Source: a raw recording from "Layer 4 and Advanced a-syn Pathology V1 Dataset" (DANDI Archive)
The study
Alpha-synuclein preformed fibrils, which seed Lewy-like aggregates, were injected into mouse primary visual cortex (V1), and neuronal calcium was imaged there in living mice: layer 4 activity 3-6 months after injection, and advanced pathology in a separate line at 11-13 months.

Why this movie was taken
It is one of many recordings, not picked for its content and possibly uneventful. Live Scnn1a-Cre:GCaMP8s mouse 1271, 4 months after injection; the file does not say whether it received fibrils or was a control. Two-photon imaging of GCaMP8s, targeted mainly to layer 4 excitatory neurons; it brightens when they fire and does not label aggregates. Left: fluorescence, fixed contrast. Right: same field, dF/F above each pixel's 30th percentile in this clip, black 0% to white +71%; fine speckle is noise, embossed edges are tissue motion. The run is labelled DG, read as drifting gratings; stimulus times are not stored. Raw rate 10 Hz; raw frames 828-1427 of 1500, 4 averaged per frame (0.4 s), 150 frames, 0-59.6 s. Frames were rigidly aligned (up to 4 px), resized and smoothed; no bleaching correction is stated. Scale not recorded; the picture may be rotated or mirrored.

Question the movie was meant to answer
Which labelled cells, if any, change brightness during the visual stimulation run, when, and are changes shared across the field?

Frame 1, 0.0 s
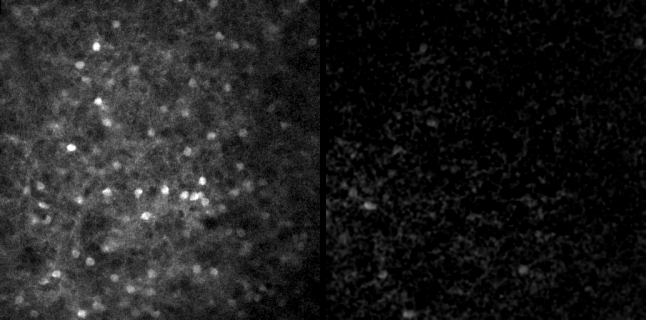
Layer 4 excitatory neurons of mouse primary visual cortex are at or near their baselines as this clip opens. These Scnn1a-Cre cells normally receive visual input from the thalamus, amplify it through connections with one another and pass much of it to layer 2/3. When one fires, calcium enters through voltage-gated channels and binds GCaMP8s, so the soma brightens within a fraction of a second and dims as calcium is cleared. Drifting gratings should recruit neurons that prefer the direction shown, while arousal or locomotion could shift many together. Fibril-seeded alpha-synuclein might alter this balance, but this animal's treatment is unknown and aggregates are unlabelled.

Dozens of compact somata stand out from a diffuse haze, probably dendrites, axons and out-of-focus cells; the dark gaps are probably vessels or unlabelled tissue. Most of the brightest somata are nearly absent from the dF/F map, so their brightness probably reflects indicator level or steady calcium rather than a fresh burst. Only a few scattered cells, including one round soma in the close-up, sit modestly above baseline, consistent with sparse firing or the tail of earlier transients. No field-wide activation is present, and one frame cannot link these cells to a stimulus.

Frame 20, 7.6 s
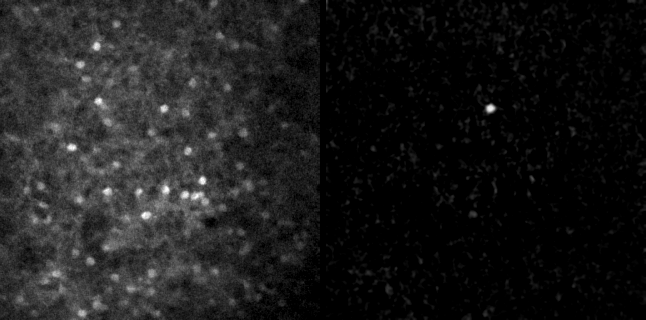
One layer 4 neuron near the middle of the field has fired in at least two episodes while most labelled neighbours stayed quiet. Its soma is barely above baseline at 2.4 s, bright by 4.0 s, fades through 5.2 and 6.4 s, then climbs again to near the top of the dF/F scale at 7.6 s. The second rise implies a new round of spikes and calcium entry, since clearance alone could only dim it.

Other cells act on their own schedules: one weaker soma is up at 4.0 s and gone by 5.2 s, and another, lower in the field, flares at 6.4 s and is almost back by 7.6 s. That cell's dimmer centre fits GCaMP8s being largely excluded from the nucleus. Such staggered, sparse firing could reflect different direction preferences or spontaneous activity; without stimulus times, neither can be assigned. A faint, widespread lift at 1.2 s is gone by 2.4 s and could be neuropil activity or tissue motion, so it is not evidence of shared firing.

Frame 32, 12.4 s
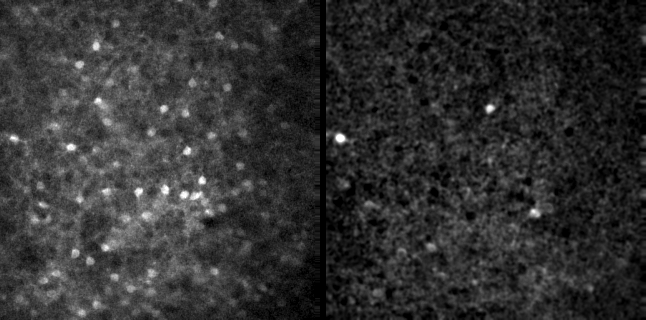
Two layer 4 neurons dominate this interval, each probably firing in repeated bouts. The central cell stays bright to 8.4 s, falls to near baseline by 10.0 s, is strongly active again from 10.4 to 10.8 s, dims at 11.6 s and rises again at 12.4 s. A cell near the field's edge, quiet at 7.6 s, brightens at 8.4 s, fades partway, returns to the top of the scale at 10.4 s, dips, and is near maximal again by 12.4 s. Their bouts overlap twice, so a common drive is possible, but their intervening falls differ, which argues against a locked pair.

Several other somata rise at 10.8 s and are gone by 11.6 s. At that moment more than half of the labelled somata fall clearly below their own resting level, so axial brain movement, which rigid alignment cannot correct, probably explains these brief changes and part of the edge cell's dip.

The diffuse lift at 12.4 s is different. Quiet somata keep their resting brightness and look dark only because the tissue around them brightens. Returning activity in the neuropil, the mesh of dendrites and axons, is therefore the better reading, with the soma beside the dark gap rising in the same lift.

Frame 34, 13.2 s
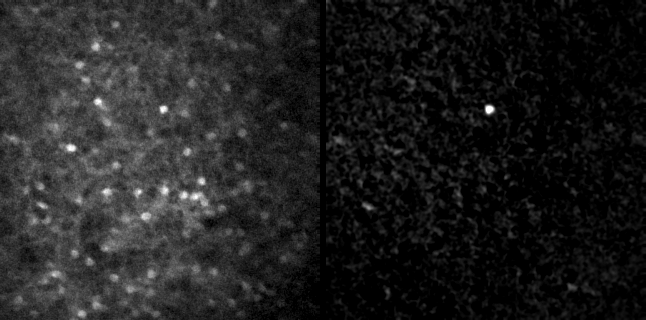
The central layer 4 neuron is still in its active bout, brightening further from 12.4 s to reach the top of the dF/F scale at 12.8 s and stay there at 13.2 s. It probably keeps firing, so calcium entry outpaces clearance. Because it rises while most of the field dims, a global brightness change cannot explain it.

The edge neuron diverges: near maximal at 12.4 s, it is much weaker by 12.8 s and almost at baseline by 13.2 s. That is fast but plausible for GCaMP8s once spiking stops, and further evidence that the two are not locked together.

The diffuse lift collapses by 13.2 s, leaving much of the field at or below baseline. Shared neuropil activity may have ended, but several somata darken while a few others become clearer, so an axial shift probably contributes, perhaps even to the edge cell's fall. The soma beside the dark gap fades within 0.4 s and remains ambiguous for the same reason.

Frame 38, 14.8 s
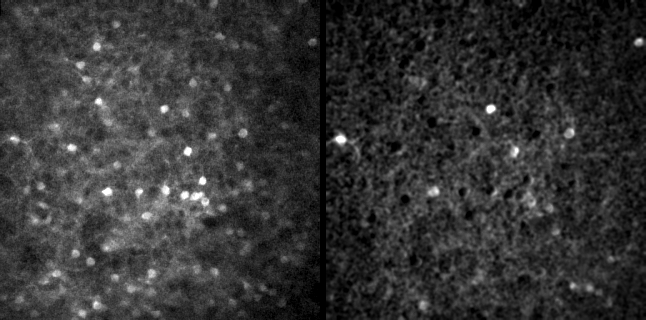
Layer 4 activity is less sparse by 14.8 s: about ten somata now stand out from their surroundings. The central neuron loses about half its signal by 13.6 s, stays there at 14.0 s, then is near maximal again at 14.4 and 14.8 s. Because the tissue is well matched to its usual plane during the dip, a slowing and then renewal of spiking is a good reading.

A soma at one edge of the field rises from weak to near maximal at 14.8 s, and a thin curved process beside it becomes visible. That fits strong firing with calcium entering a dendrite, although the process could also have moved into focus. Another soma near the opposite edge becomes bright, while one low in the field peaks earlier, at 14.0 s, and fades. A second mid-field neuron joins from 14.4 s and is strong by 14.8 s.

Embossed cell edges at 14.4 s show a brief tissue displacement. The dark spots at 14.8 s are not further evidence for it: those somata remain near their own baselines while the neuropil around them brightens, as expected when some cells stay silent in a more active network. Shared recruitment of a modest group is therefore plausible.

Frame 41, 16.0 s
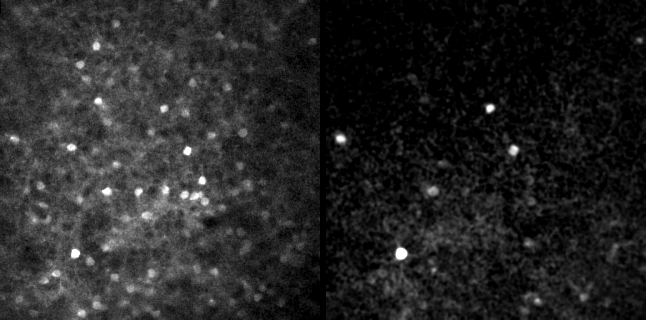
A layer 4 neuron low in the field has begun a strong spike burst. Its soma is near baseline at 14.8 s, slightly raised at 15.2 s and at the top of the dF/F scale at 15.6 and 16.0 s. The rapid rise fits GCaMP8s reporting many closely spaced spikes, and its persistence suggests that calcium entry is still keeping pace with clearance.

Two mid-field neurons and the edge neuron with the curved process also stay bright, whereas the soma near the opposite edge fades. About ten somata are active together here, but they start and stop separately, possibly reflecting different tuning or spontaneous firing.

The diffuse lift grows to a peak at 15.6 s, then collapses by 16.0 s. The surroundings of cells lose about 12% of their light, while resting somata lose proportionally less, and a faint lift survives in the lower part of the field only. A detector offset or stray light would change every region by the same amount, and a simple loss of focus would dim the somata, so a sudden drop in neuropil activity is the better reading. The dark spots vanish because silent somata no longer sit in a brighter surround. The strongest somata remain compact and bright through it.

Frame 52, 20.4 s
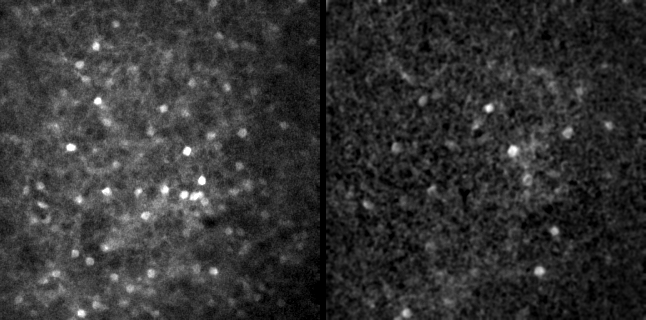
The low layer 4 neuron winds down its burst: its soma is still at the top of the scale at 16.8 s, then dims stepwise and is near baseline by 20.4 s. GCaMP8s half-decays in about 0.2 s in mouse brain [PMC10060165], so its firing must have tapered. A neighbour above it appears by 17.2 s, peaks near 18.4 s and has mostly faded by 20.4 s. The edge neuron is much weaker by 16.8 s and nearly quiet by 18.0 s.

The rest of the field falls to a shared low at 18.4 and 18.8 s, when the two mid-field neurons are also nearly silent, then lifts broadly by 19.6 s. One mid-field neuron is bright again by then, the other by 20.4 s. Because resting somata stay crisp and lose less light than their surroundings, and two neurons remain raised, a lull in neuropil activity is the best reading, perhaps a pause in visual drive or lower arousal.

The lift at 19.6-20.4 s brings up to ten active somata with it, including two lower ones already raised at 19.6 s. Dark spots at 20.4 s are silent somata near their own baselines, not a sign of movement, so this looks like renewed network activity that recruits some cells and skips others.

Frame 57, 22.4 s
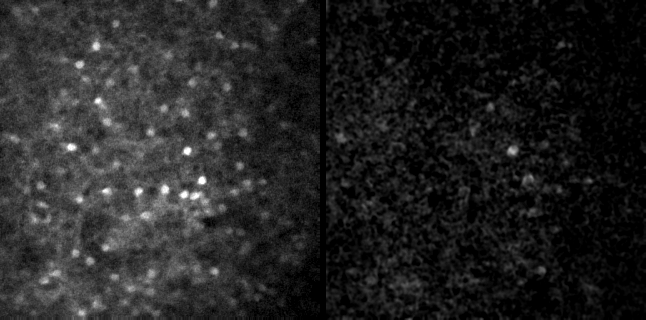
Layer 4 activity ebbs over these two seconds, and the central neuron drops out before its mid-field partner. The central cell is still bright at 20.8 s, but weak by 21.6 s and close to the level of its surroundings at 22.0 s, which fits spiking that slows as calcium clearance catches up. The other mid-field neuron, lower in the field, outlasts it: it is near the top of the dF/F scale at 20.8 and 21.6 s and still moderately raised at 22.4 s. The pair that rose in the same lift therefore ends at different times. The two lower somata also fade, one by 21.6 s and the other more gradually.

The haze drops too, fitting less neuropil activity. A slight displacement at 21.6-22.0 s makes the brief somata seen near one side less certain; they could be short bursts or cells shifted a little. The crescent beside the surviving mid-field neuron outlines an already bright soma and carries a short process at 20.8 s. Displacement could draw such an outline, but modest calcium entry into that cell's cytoplasm and dendrite would too, with the nucleus left dim.

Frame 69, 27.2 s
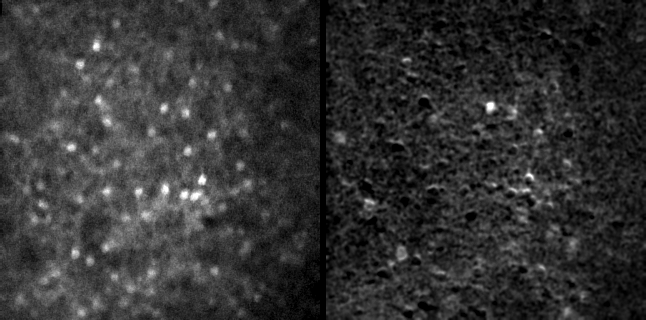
Layer 4 passes through a deep lull, then the central neuron starts a new burst. The mid-field neuron that outlasted it, still moderately raised at 22.4 s, is weak by 23.2 s, and by 24.8 s almost no soma stands out. The haze also reaches its low then, about 10% below baseline, while resting somata stay crisp and lose only about half as much. Reduced neuropil activity is a better explanation than defocus. It may reflect a pause in visual drive or lower arousal.

The haze lifts across the field by 25.6 s, before somata visibly blur, so returning neuropil input is the best reading of its onset. Embossed edges at 26.0 and 27.2 s show the tissue moving, which makes the two brief somata at 26.4 s uncertain.

The central neuron, silent at 24.4-25.6 s and unremarkable at 26.4 s, climbs by 26.8 s and reaches the top of the dF/F scale at 27.2 s as a filled, compact soma. It is the same cell that fired in bouts from the start of the clip, so its quiet spell was a pause. Its burst is probably real, because displacement edges or dims most other somata. The mid-field neuron below does not join it.

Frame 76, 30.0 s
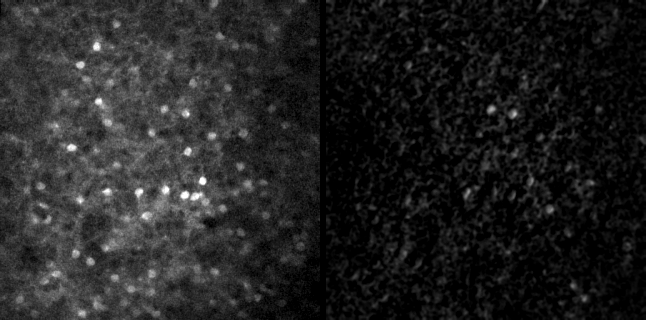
The central layer 4 neuron sustains its renewed burst, then winds down. Its soma stays at the top of the dF/F scale from 27.2 to 29.2 s, fades by 29.6 s and is only moderately raised at 30.0 s. It remains compact after the embossed edges disappear, which strengthens the reading of real firing. Sustained spiking probably kept calcium high, and the fall suggests that spiking slowed or stopped and clearance took over.

A close neighbour becomes clearer from 29.6 to 30.0 s as this cell dims, so the two do not share one time course. About ten other somata rise modestly around 28.0-28.4 s, most of them briefly and in step with the haze, which suggests that a shared input recruits a few cells weakly while the central neuron responds for longer.

The haze peaks at 28.0 s, when tissue movement is minor, which favours neuropil activity as its source. It drops by 28.8 s, recovers at 29.2 s, then is nearly back to baseline at 30.0 s while resting somata stay crisp, consistent with another lull in shared input or arousal.

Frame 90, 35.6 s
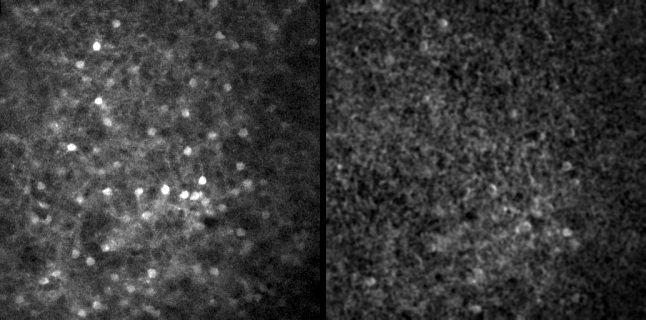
Layer 4 quietens, then the diffuse activity returns across the whole field. The central neuron makes one more brief burst: moderately raised at 30.0 s, its soma is near the top of the dF/F scale at 30.8 s, weak by 32.0 s and close to baseline by 33.6 s. Its close neighbour fades at 30.4-30.8 s and is only modestly raised at 32.0 s, further evidence that the two fire independently.

The haze is low from 30.4 to 32.0 s while resting somata keep their brightness, so reduced neuropil activity, perhaps from less visual drive or arousal, again fits better than defocus. A small lift at 32.4 s interrupts the lull, and by 33.6 s almost no soma stands out.

A faint lift covers one corner at 34.8 s and spans the field by 35.6 s, about 17% above baseline. Resting somata keep their positions and brightness, so this is probably returning neuropil activity rather than a shift of focus. The central neuron's soma almost merges with its surroundings because the cell is silent: its signal is back at the dim level it had before its first burst, while its neighbour is unchanged. About ten somata rise modestly with the haze, without a strong burst.

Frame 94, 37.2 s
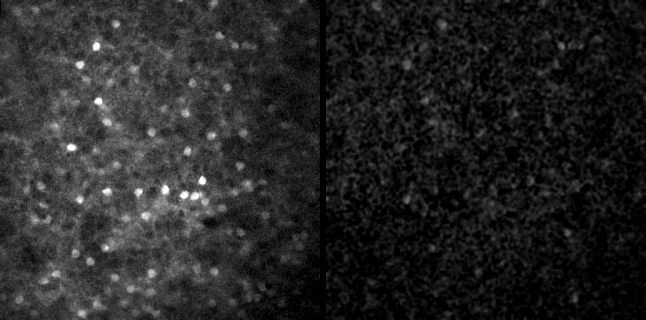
Layer 4's diffuse signal reaches its highest level of the clip so far and then collapses, with many cells joining weakly and none firing a sustained strong burst. The haze is about 23% above baseline at 36.0 s, still raised at 36.8 s, and mostly gone by 37.2 s. Quiet somata keep at least their resting brightness at the peak and cell outlines stay in place, so tissue movement is not a good explanation. A volley of input to the neuropil that then stops fits better, and GCaMP8s is fast enough to report such a fall.

Between 11 and 19 somata stand modestly above their surroundings from 35.6 to 36.8 s. Two cells toward one end of the field brighten most at 36.8 s, one with a process beside it and the other with a row of small spots, and thin processes show elsewhere at 36.4 s. Calcium entering soma and dendrite together would look like this. Both cells remain weakly raised after the haze falls, which supports modest firing. The central neuron does not rejoin, so the shared input reaches many cells but does not drive them equally.

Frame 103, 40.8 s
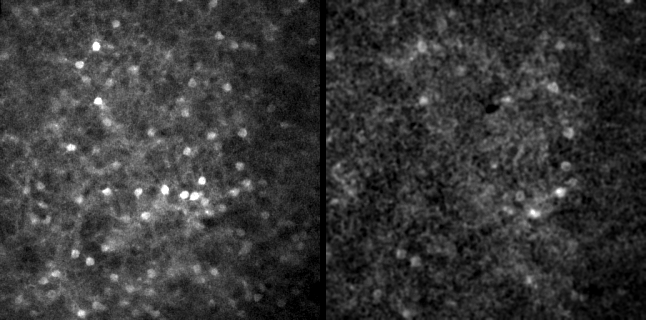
Layer 4 drops into another lull, then several neurons fire in turn. The haze is at its low by 38.4 s with resting somata unchanged, so reduced neuropil activity again fits better than defocus; it returns by 39.2 s. One soma toward the sparsely labelled side is then strongly raised, but fades by 40.0 s, consistent with a brief burst.

The cell with the row of small spots brightens at 39.6 s and further at 40.0 s, with a short process beside it, while the haze falls. That favours real firing, and makes its modest rise at 36.8 s more believable. It fades by 40.8 s. Another soma, near the dark gap, holds through the same dip and is brighter at 40.8 s, so its calcium is probably building with continued spikes.

The soma beside the gap begins to rise at 40.4 s and is near maximal at 40.8 s, as a broad lift spreads and about sixteen somata stand above their surroundings. The new dark spot is the silent central neuron: its earlier bouts raised its reference level, so it now falls below it. It is not evidence of movement, and a shared volley that recruits some cells and leaves others out is plausible.

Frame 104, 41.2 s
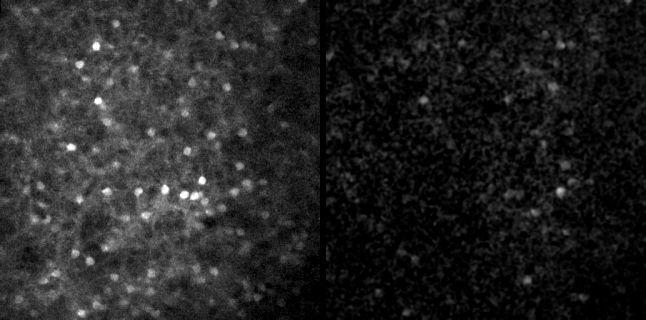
The shared lift across layer 4 collapses within 0.4 s, but the soma near the dark gap stays the brightest in the dF/F map, only a little dimmer and now compact and round. Its signal has outlasted both this fall and the earlier dip, so a real spike burst, now perhaps slowing, is the best reading.

The soma beside the gap, near maximal at 40.8 s, drops to less than half that level, and a nearby ring-shaped soma disappears. GCaMP8s half-decays in about 0.2 s in mouse brain [PMC10060165], so cells that stop spiking can dim this fast. Resting somata stay in place and lose proportionally less light than their surroundings, which favours an end to a shared volley of neuropil and somatic activity over tissue shifting in depth. The isolated dark spot disappears because the surround of the silent central neuron darkens to match it.

One soma lower in the field and another toward the opposite side stay modestly raised, so firing that outlasts the volley is sparse and individual.

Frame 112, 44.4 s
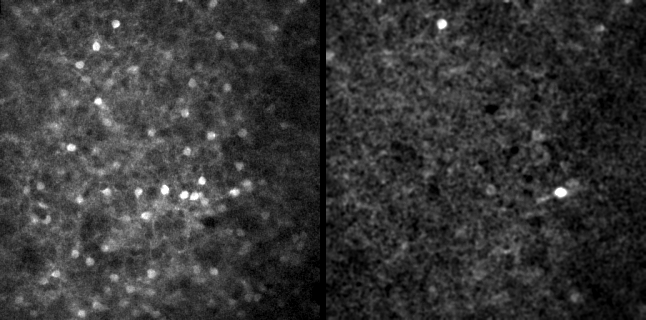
Layer 4 passes through another deep lull, then two neurons fire strongly as the haze returns. The soma near the dark gap fades by 41.6 s and is almost at baseline by 42.4 s, which fits its earlier burst ending. The whole dF/F map is then nearly empty while resting somata stay crisp, again favouring reduced neuropil activity over defocus.

The same neuron is bright again by 44.0 s and at the top of the scale at 44.4 s, so it has begun a new spike bout. A thin process extends from its soma at 44.0 s and brightens at 44.4 s without any sign of displacement, so calcium is probably rising in one of its neurites too. A second neuron, far across the field, is modestly raised at 44.0 s and near maximal at 44.4 s. Shared drive could recruit both, but two cells do not establish it.

The broad lift at 44.4 s scales with how strongly each patch of tissue is labelled and leaves cells in place, so returning neuropil activity is the best reading. The dark spots are silent somata, including the central neuron, standing in a brighter surround. The faint ring-shaped somata remain uncertain.

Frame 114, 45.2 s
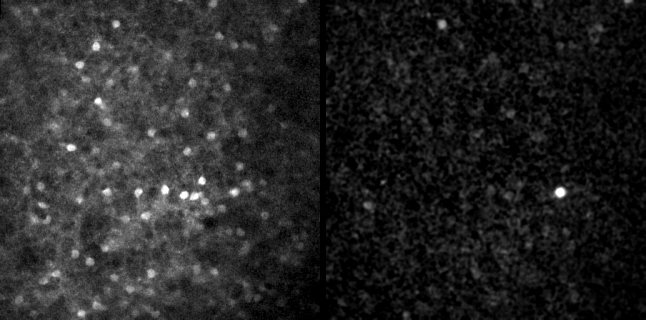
The layer 4 neuron near the dark gap keeps firing strongly while its distant partner winds down. The first soma stays at the top of the dF/F scale through 45.2 s, compact and round after the haze collapses, so continued spiking probably still offsets calcium clearance. The other is bright to 44.8 s but only moderately raised by 45.2 s, a fall GCaMP8s can report once spiking slows or stops. Their bouts overlap but end differently, which gives little support for a locked pair.

The haze persists to 44.8 s, then drops across the field within 0.4 s. Cell surroundings lose about 10% of their light and bright resting somata much less, with no shift of cell outlines, so a volley of neuropil activity has probably ended. The thin process beside the first soma fades over the same 0.4 s while that soma stays bright. A neurite has little volume for its membrane area, so its calcium can clear sooner than the soma's once the most intense spiking passes; no movement is needed to explain it. One weak soma near the opposite edge remains raised, consistent with modest independent firing.

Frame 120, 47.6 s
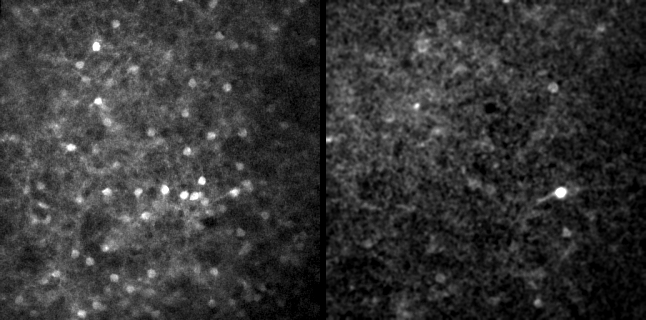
The layer 4 neuron near the dark gap ends one spike bout and begins another, while its distant partner stays out. Its soma is still bright at 46.0 s, only weakly raised at 46.4 and 46.8 s, then climbs through 47.2 s back to the top of the dF/F scale at 47.6 s. Calcium clearance probably overtook entry before spiking resumed. The partner fades to near baseline by 46.4 s and does not rejoin, further weakening the idea of a locked pair.

The haze almost vanishes at 46.4 s while resting somata stay crisp, consistent with another neuropil lull, then lifts broadly by 47.2 s, most strongly at one side of the field. That patchiness and the stable cell outlines favour returning input over movement; the dark spot is the silent central neuron.

The thin process beside the active soma brightens from 47.2 s, as it did at 44.0 s. Reappearing at the start of a second bout, it behaves like that cell's own neurite filling with calcium when spiking is most intense. The ring-shaped somata and small bright point at 47.2-47.6 s are not secure new recruits.

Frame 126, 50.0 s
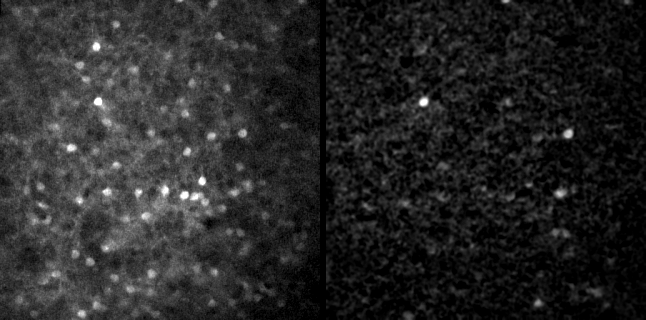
Activity in layer 4 passes between individual neurons as the diffuse signal ebbs. The neuron near the dark gap stays at the top of the dF/F scale through 49.2 s, dims slightly by 49.6 s and is only moderately raised at 50.0 s, so its spiking probably slowed. A neuron beside it, raised at 48.0 s, is near maximal at 48.8 s, then dips but is still bright at 50.0 s. Another, near the lower edge, flares at 48.4-49.2 s. Their bouts overlap without sharing a time course.

Across the field, another neuron is moderately raised at 49.2 s and near maximal at 50.0 s as a compact, round soma. Rising while the haze falls favours a real spike burst.

The thin process fades by 48.4 s while its soma stays maximal, as in the previous bout, so neurite calcium again seems to clear first. The haze peaks at 48.0 s and drops gradually after 48.8 s, fitting waning neuropil input. Its recent peaks, at 36.0, 40.8, 44.8 and 48.0 s, come roughly every 4 s. A regular visual stimulus could pace them, although stimulus times are not stored.

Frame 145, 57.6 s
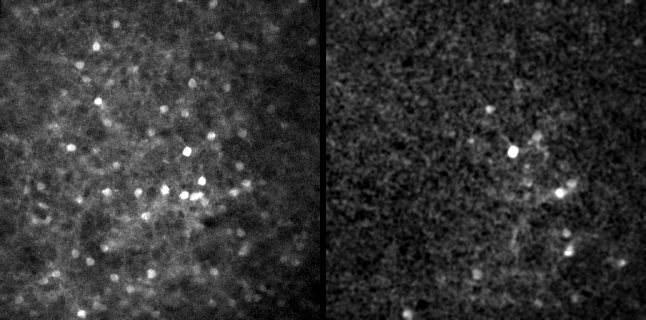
The widest recruitment of layer 4 neurons so far comes at 52.0-52.8 s, when about 16-22 somata stand above their surroundings for three successive frames. The neuron near the dark gap and a mid-field neuron are maximal then, and one at the lower edge flares through 53.6 s. Compact somata with little displacement make this a credible shared volley, though most rises are modest. The neuron across the field has dimmed by 51.2 s and is quiet by 53.6 s.

At 55.2 s nearly the whole dF/F map falls below baseline, with mainly bright resting somata surviving. The loss is greater where labelling is denser, unlike stray light or a detector offset, and resting somata lose less than their surroundings, so a deep neuropil lull is the best reading. The neuron near the dark gap is still the brightest cell.

The central neuron, silent since about 34 s, then reappears: it is raised from 56.4 s and clear at 57.6 s. Its neighbours look unchanged, so it was quiet in the interval rather than out of focus. The mid-field neuron, almost at baseline at 55.2 s, is maximal again by 57.2 s, implying renewed calcium entry. Slight embossing at 56.4 s leaves only the weakest recruits doubtful.

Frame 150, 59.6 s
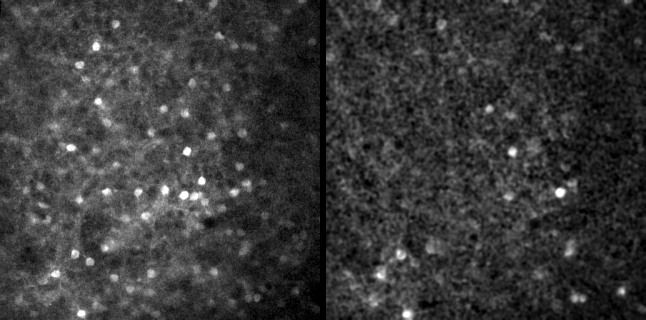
Several layer 4 neurons are still firing as the clip ends. The mid-field neuron eases only slightly from 57.6 s and is still bright at 59.6 s, consistent with a little less spiking. The neuron near the dark gap stays at the top of the dF/F scale, so repeated spikes probably still replenish its calcium. The central neuron remains clearly raised from 57.6 s to the end. The lower-edge neuron dips at 58.4 s, then brightens from 58.8 s, suggesting a renewed bout.

Two neighbouring somata near one corner brighten abruptly at 59.6 s, with fine processes around them. One is the low neuron that burst at 15.6-16.8 s. The haze lifts at the same time, but cells stay in place, so they have probably begun to fire together; no later frame can show whether it lasts. An earlier lift at 58.4-58.8 s brings one brief distant soma.

Across the clip, individual neurons fire in staggered bouts on top of a shared, mostly diffuse signal that rises about every 4 s. The same period appears in other runs of this dataset, from this and other mice, so a regular stimulus cycle probably paces it. Without stimulus times, no bout can be assigned to a particular grating.

